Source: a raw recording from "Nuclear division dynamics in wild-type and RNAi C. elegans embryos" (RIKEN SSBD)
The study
A collection of 3D time-lapse recordings of early C. elegans embryos, either wild type (N2) or with one gene silenced by RNAi, made to measure nuclear division dynamics.

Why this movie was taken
It is one of many routine recordings, not chosen for what it shows, and may be uneventful. One embryo is filmed after RNAi of ykt-6 (B0361.10); a second ykt-6 recording and several wild-type ones are listed with it. How strongly the gene was silenced is not stated. Imaging is label-free DIC: no fluorescent marker, and contrast comes from differences in refractive index. The six panels are six focal planes of the same embryo, 3.5 µm apart, in reading order, so a nucleus can pass from one panel to the next. They are separate planes, not a projection. Scale 0.158 µm per pixel. There are 167 frames, 40 s apart, from 0 to 110.7 min; time since fertilisation is not recorded and anterior is not marked. Frames were shrunk and divided by their median brightness, so absolute brightness cannot be compared over time. 133 frames are missing and black, leaving about 34 usable, so events in the gaps cannot be seen or timed exactly.

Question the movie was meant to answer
When and where do nuclei divide in an early embryo after ykt-6 RNAi, and does this differ from wild type?

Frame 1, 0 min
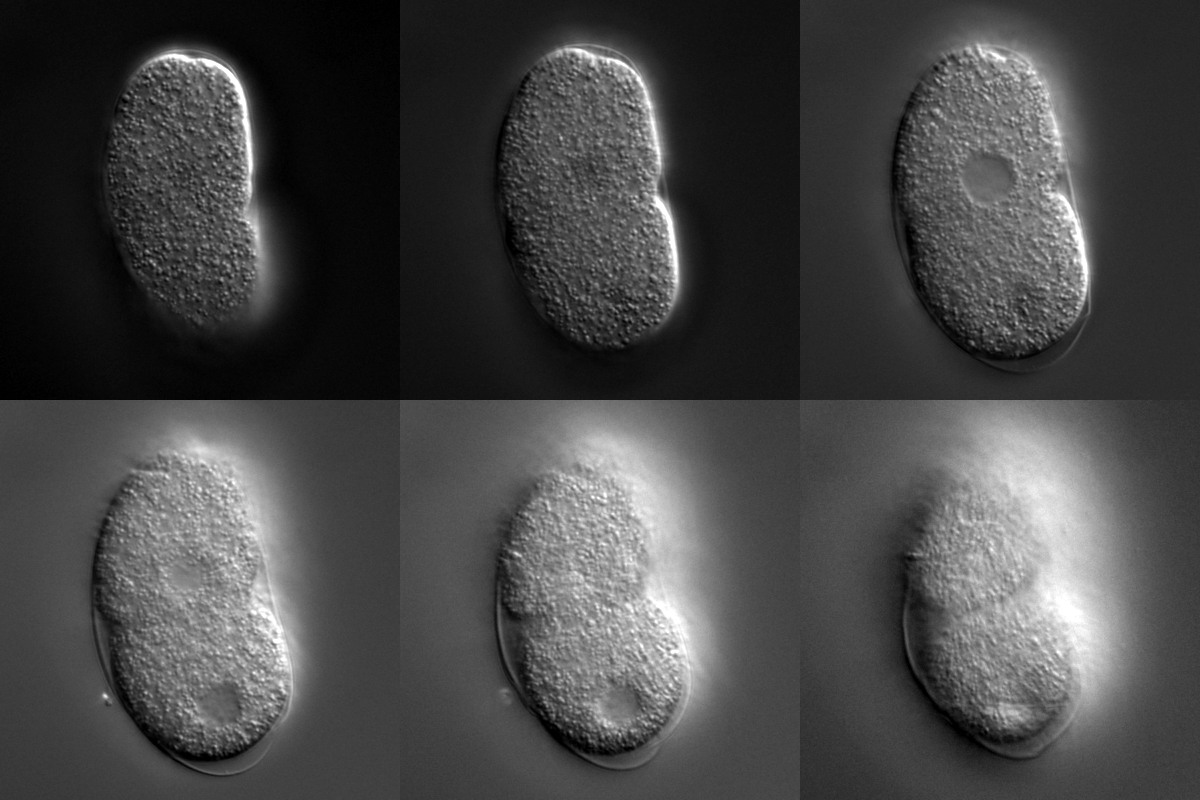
This is a one-cell *C. elegans* embryo shortly before its first mitosis, with the egg and sperm pronuclei still apart inside one yolk-filled cytoplasm. Each pronucleus excludes yolk granules and so appears as a smooth disc. One lies near mid-embryo, the other close to one pole, in deeper planes. The polar one is probably the sperm pronucleus, which would make that end posterior; the other is probably the egg pronucleus, already migrating toward it.

The indentation at mid-length is best read as the pseudocleavage furrow. It cuts in deeply, but no membrane crosses the middle planes, and the nuclei do not sit centrally in two daughter cells. In wild type, actomyosin flowing anteriorward during PAR polarisation produces this furrow, which then regresses. The notched cortex at the presumed anterior end fits that contractility.

Normally, sperm-derived centrosomes nucleate microtubules, dynein draws the pronuclei together, and the joined pair centres, rotates and divides unequally into a larger AB and smaller P1. YKT-6 is an R-SNARE for membrane fusion in secretory traffic, so its loss might disturb eggshell formation, nuclear envelopes or cytokinesis. So far polarity and cortical contraction appear intact, although much maternal protein may persist after RNAi.

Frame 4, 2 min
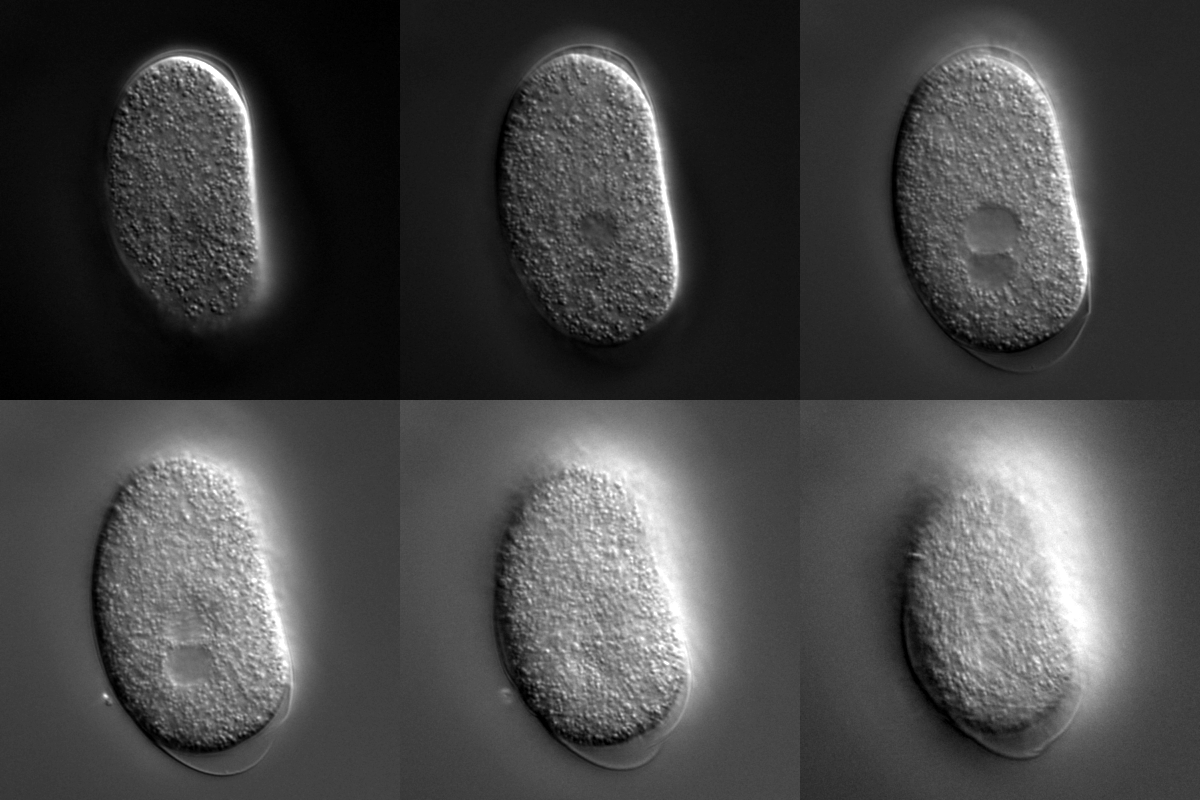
The two pronuclei have met in the presumed posterior half, consistent with microtubules from the sperm centrosomes capturing the egg pronucleus and dynein drawing the two together. They now lie pressed against each other about two-thirds of the way along the embryo, with a flattened boundary between them. The egg pronucleus has moved posteriorly, while the sperm pronucleus has left its pole and risen into shallower planes, each shifting several micrometres. In wild type, meeting also happens off-centre on the posterior side, because the egg pronucleus does most of the travelling.

The furrow has gone and the cortex is smooth, including at the presumed anterior end. This confirms pseudocleavage: actomyosin contractility has relaxed without dividing the cell. Both pronuclei still exclude yolk and keep distinct outlines, so their envelopes have probably not broken down.

Migration and cortical relaxation thus show no obvious defect after *ykt-6* RNAi. Centration and rotation of the pair have yet to be seen.

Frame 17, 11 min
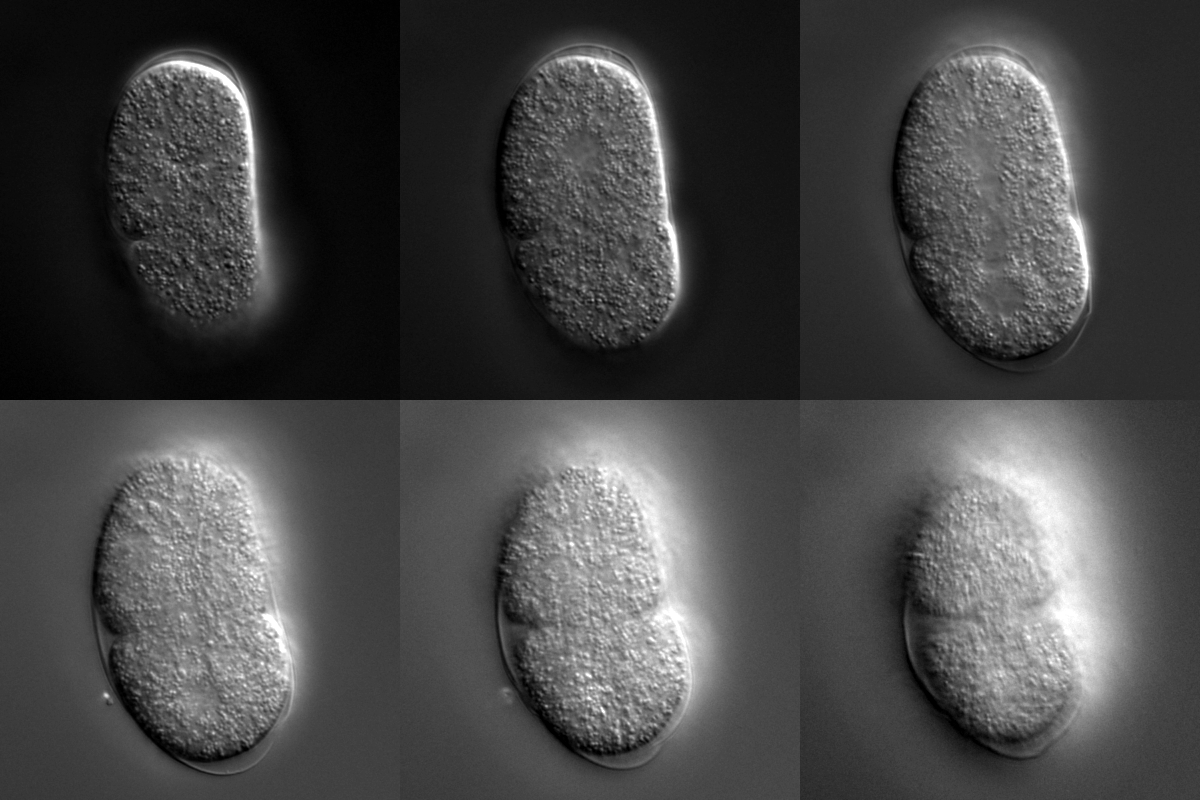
The embryo has gone through its first mitosis and is now dividing unequally. The missing frames hide pronuclear centration, rotation and envelope breakdown, but they must have happened: by 9 min both pronuclei had gone, replaced by a spindle along the long axis, already stretched to about 20 µm and visible as a yolk-free band with a clear aster at each end. By 11 min the asters lie about 23 µm apart, fitting anaphase B, when cortical dynein pulls on astral microtubules, normally harder at the posterior.

A cytokinetic furrow, at most a shallow dent on one flank at 9 min, has formed about 60% of the way from the presumed anterior end. This supports the polarity assignment and will leave AB larger than P1. It is deeper in the deeper planes than in the shallow ones, so the actomyosin ring is probably closing off-centre, as is common in wild type. The central planes remain open, and no re-formed nuclei are clear.

Roughly nine minutes separate pronuclear meeting from furrowing, with the start of meeting not seen. Membrane sealing, where lost *ykt-6* traffic might matter, is still untested.

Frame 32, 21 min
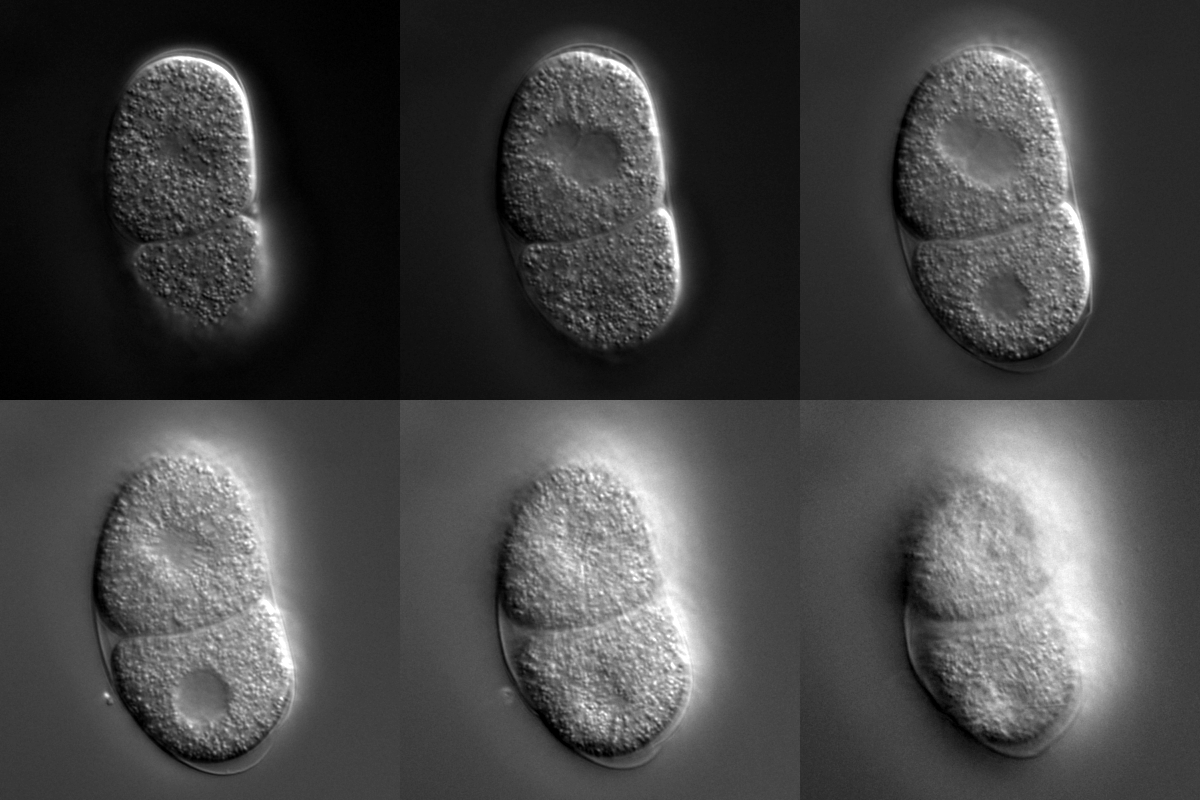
The first division has finished, and the larger AB cell is now approaching its next mitosis ahead of P1. The new membrane crossed the deeper planes by 12 min while the middle planes were still open. It crosses every plane by 16 min and still holds at 21 min, supporting off-centre ring closure and showing that the furrow did not regress. The membrane addition and sealing needed here therefore succeeded, although residual YKT-6 could have sufficed.

By 16 min both daughters had rebuilt nuclei, and a smaller clear patch lay beside AB's. By 21 min the two form a two-lobed yolk-free zone about 12 µm long, oblique across the cell, with a thin boundary still crossing it in neighbouring planes. The larger lobe is probably the nucleus in late prophase, its envelope not fully gone, and the smaller a centrosome region; a second nuclear compartment cannot be excluded. P1 keeps a round, sharply bounded nucleus. In wild type, AB leads P1 by about two minutes, through PAR-dependent differences in cell-cycle regulators such as PLK-1 and CDC-25 and in the replication checkpoint. Size and timing asymmetry thus look intact after *ykt-6* RNAi.

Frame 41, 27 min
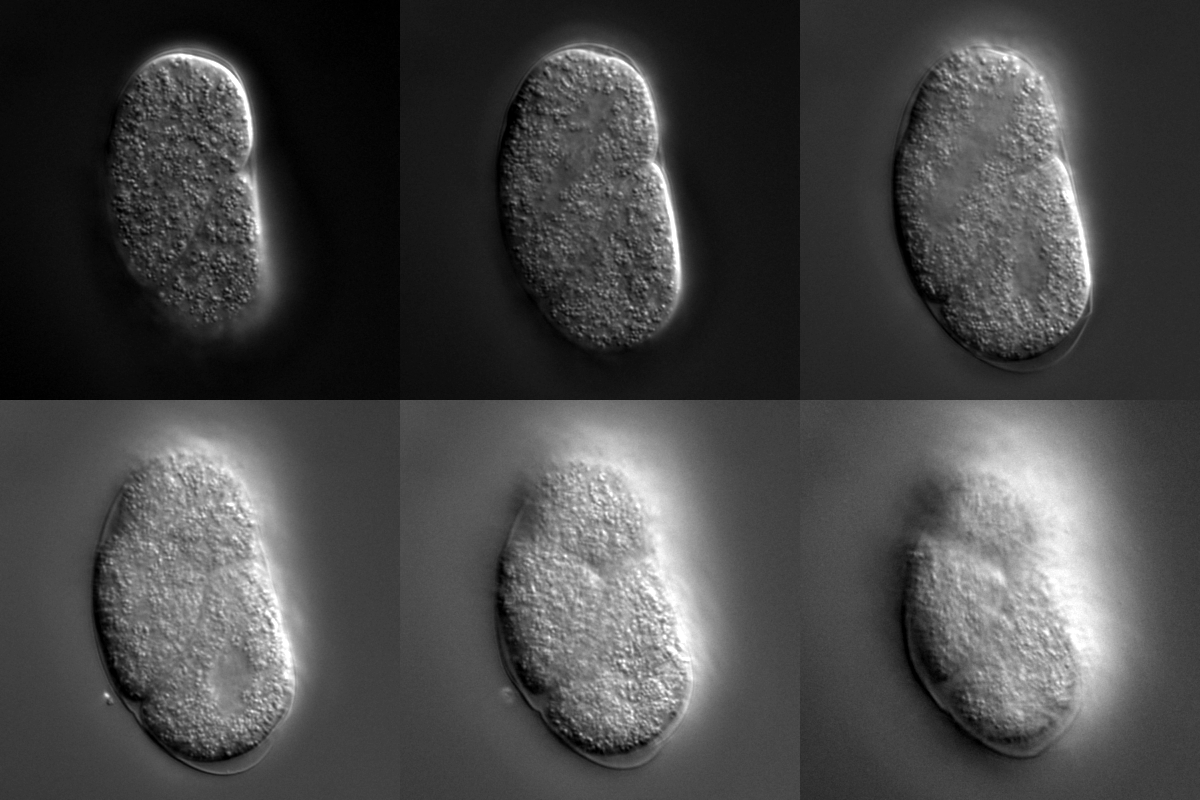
AB has gone through mitosis and is now cleaving into ABa and ABp, while P1 is only entering mitosis. By 25 min AB's broad clear zone had shrunk to a smaller, soft-edged patch, consistent with a spindle replacing the nucleus. Two minutes later two clear regions lie far apart along an oblique axis, as expected for anaphase B. A furrow separates the AB daughters in the deepest planes but not in the shallower ones, so this ring too is probably closing from one side.

As the spindle lengthened, AB's posterior half slid along one flank of P1 and P1 moved forward on the other, tilting their contact steeply. In wild type, an elongating AB spindle confined by the eggshell skews similarly.

P1's nucleus enlarged by 25 min and is now elongated and indistinct, suggesting envelope breakdown. AB's lead therefore persists. The cycle itself is somewhat long: AB furrows about 16 min after the zygote did, against 12–14 min in four wild-type embryos of the same series. Cooler conditions could explain that as well as *ykt-6* RNAi.

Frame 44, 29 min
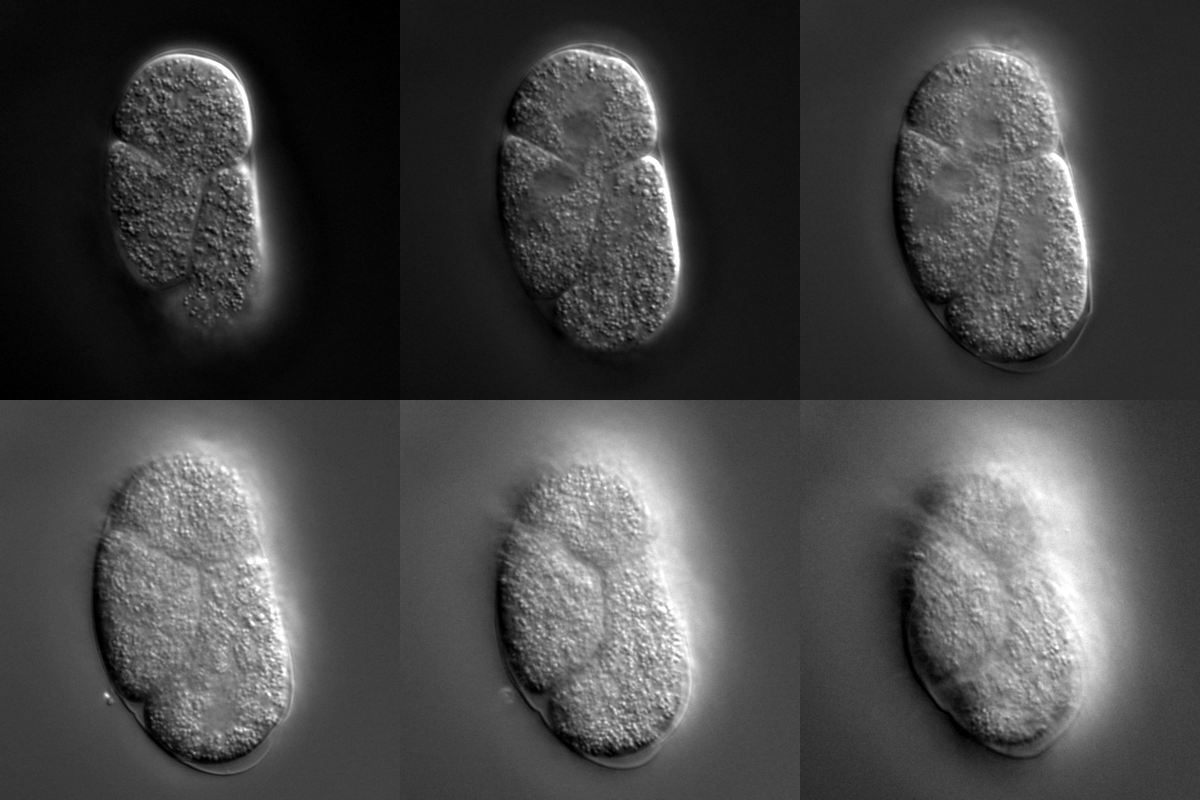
AB's cytokinesis is nearly finished: ABa now caps the presumed anterior end, and ABp lies behind it, along one flank of P1. The furrow, present only in the deepest planes two minutes ago, now reaches the P1 contact in the deeper planes. In the shallower planes it enters from the outer edge but leaves a gap near P1. This supports one-sided ring closure, with the cytoplasmic bridge probably remaining there. Small, soft-edged clear patches flank the furrow, probably re-forming daughter nuclei.

P1 has lost its compact nuclear outline. Faint yolk-free regions now lie toward its front and rear in neighbouring planes, suggesting a spindle along its long axis in metaphase or early anaphase. In wild type, dynein at the AB–P1 contact, near the midbody remnant, has by this stage rotated P1's centrosomes onto that axis. No P1 furrow is clear.

ABp's position predicts the future dorsal side. A second rapid furrow shows no obvious membrane-supply defect after *ykt-6* RNAi.

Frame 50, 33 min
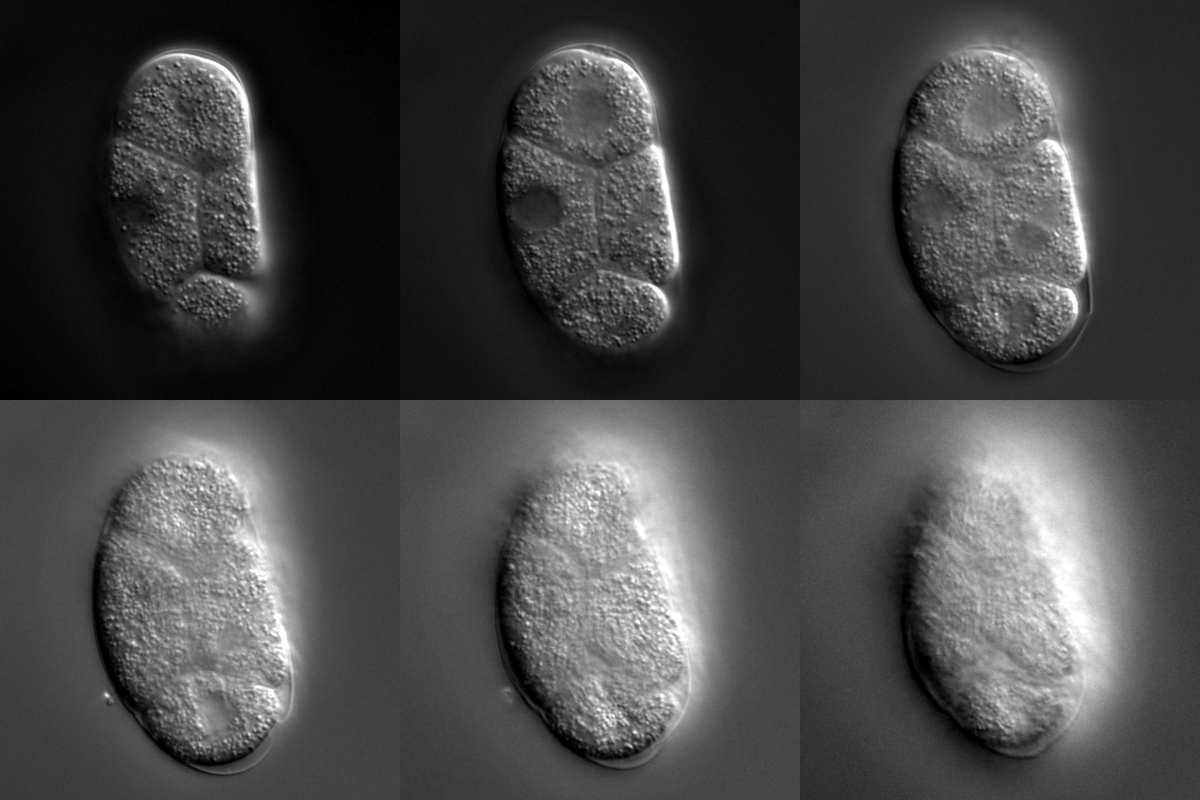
P1 has divided unequally into a larger EMS and a smaller P2, giving a four-cell embryo in the normal diamond arrangement. A new membrane, absent at 29 min, now separates the posterior cap, P2, from EMS and is clear in the shallower planes. P2's smaller size indicates that the germline lineage kept its polarity and posteriorly displaced spindle. The ABa–ABp boundary has also lost its gap near P1, so that furrow has closed there.

ABa and ABp have rebuilt large, round nuclei that have moved from beside the furrow into their cell bodies, probably positioned by centrosomal microtubules. EMS's nucleus is smaller, and P2's clear zone is less regular, as expected if both left mitosis later; AB's lead persists.

P2 now touches both ABp and EMS. In wild type, these contacts carry Notch signalling to ABp and Wnt signalling to EMS, though neither is visible here. A third complete cytokinesis again gives no sign of a *ykt-6* membrane-traffic defect.

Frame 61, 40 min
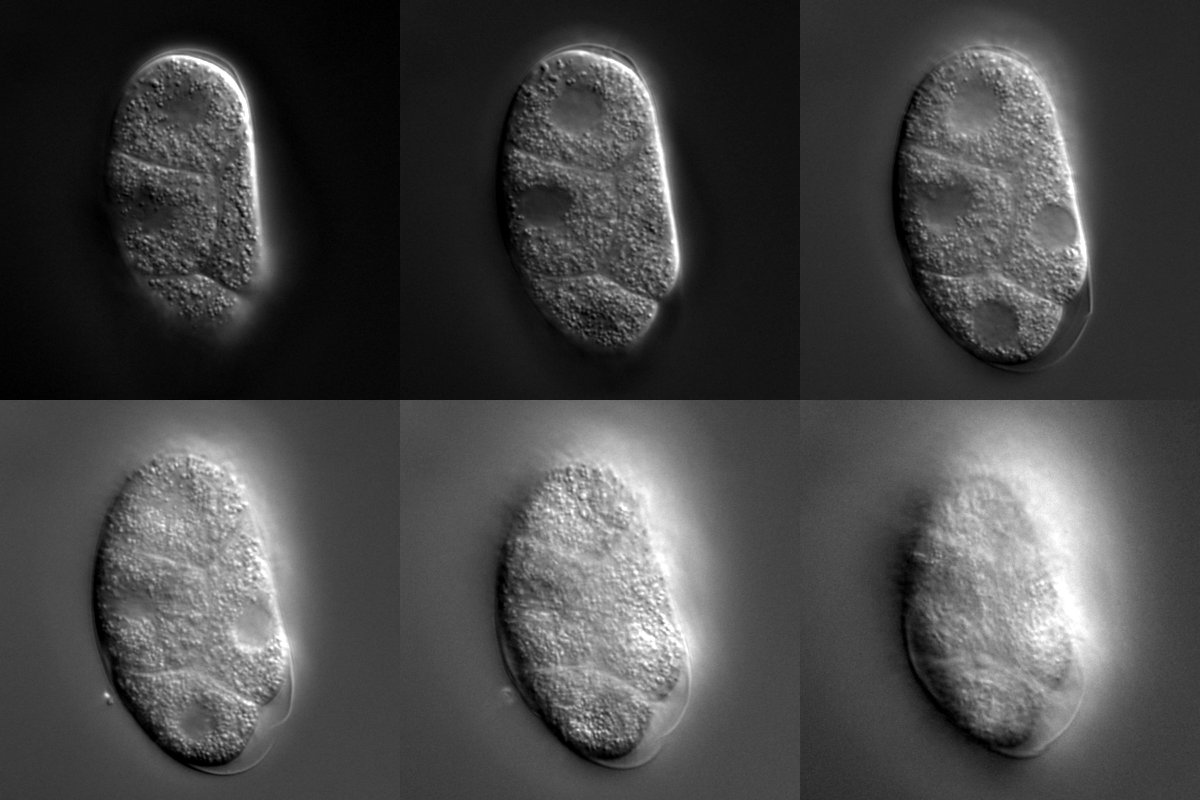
All four cells are still in interphase or prophase: no nucleus has been lost and no new furrow or membrane has formed since 33 min. P2's irregular clear zone has become a large, round, sharply bounded nucleus, so its envelope has re-formed and the nucleus has grown, probably by nuclear import. ABa and ABp keep large nuclei. About 13 minutes have passed since AB cleaved; in four wild-type embryos of the same series ABa and ABp are already dividing 13–14 minutes after that cleavage, so this embryo's cycle is running longer.

The cells have also settled together. The outer notch between ABa and EMS has smoothed out, and P2 has shifted beneath ABp, opening space inside the eggshell behind EMS. Post-mitotic relaxation of cortical tension and cadherin-based adhesion could explain this. The ABa–EMS boundary is faint, probably because it lies obliquely; this is not evidence of fusion.

EMS's nucleus has enlarged and moved against its outer cortex, away from ABp, probably pulled by centrosomal microtubules. A wild-type embryo lying in the same orientation holds its EMS nucleus there too, so this is not a *ykt-6* defect.

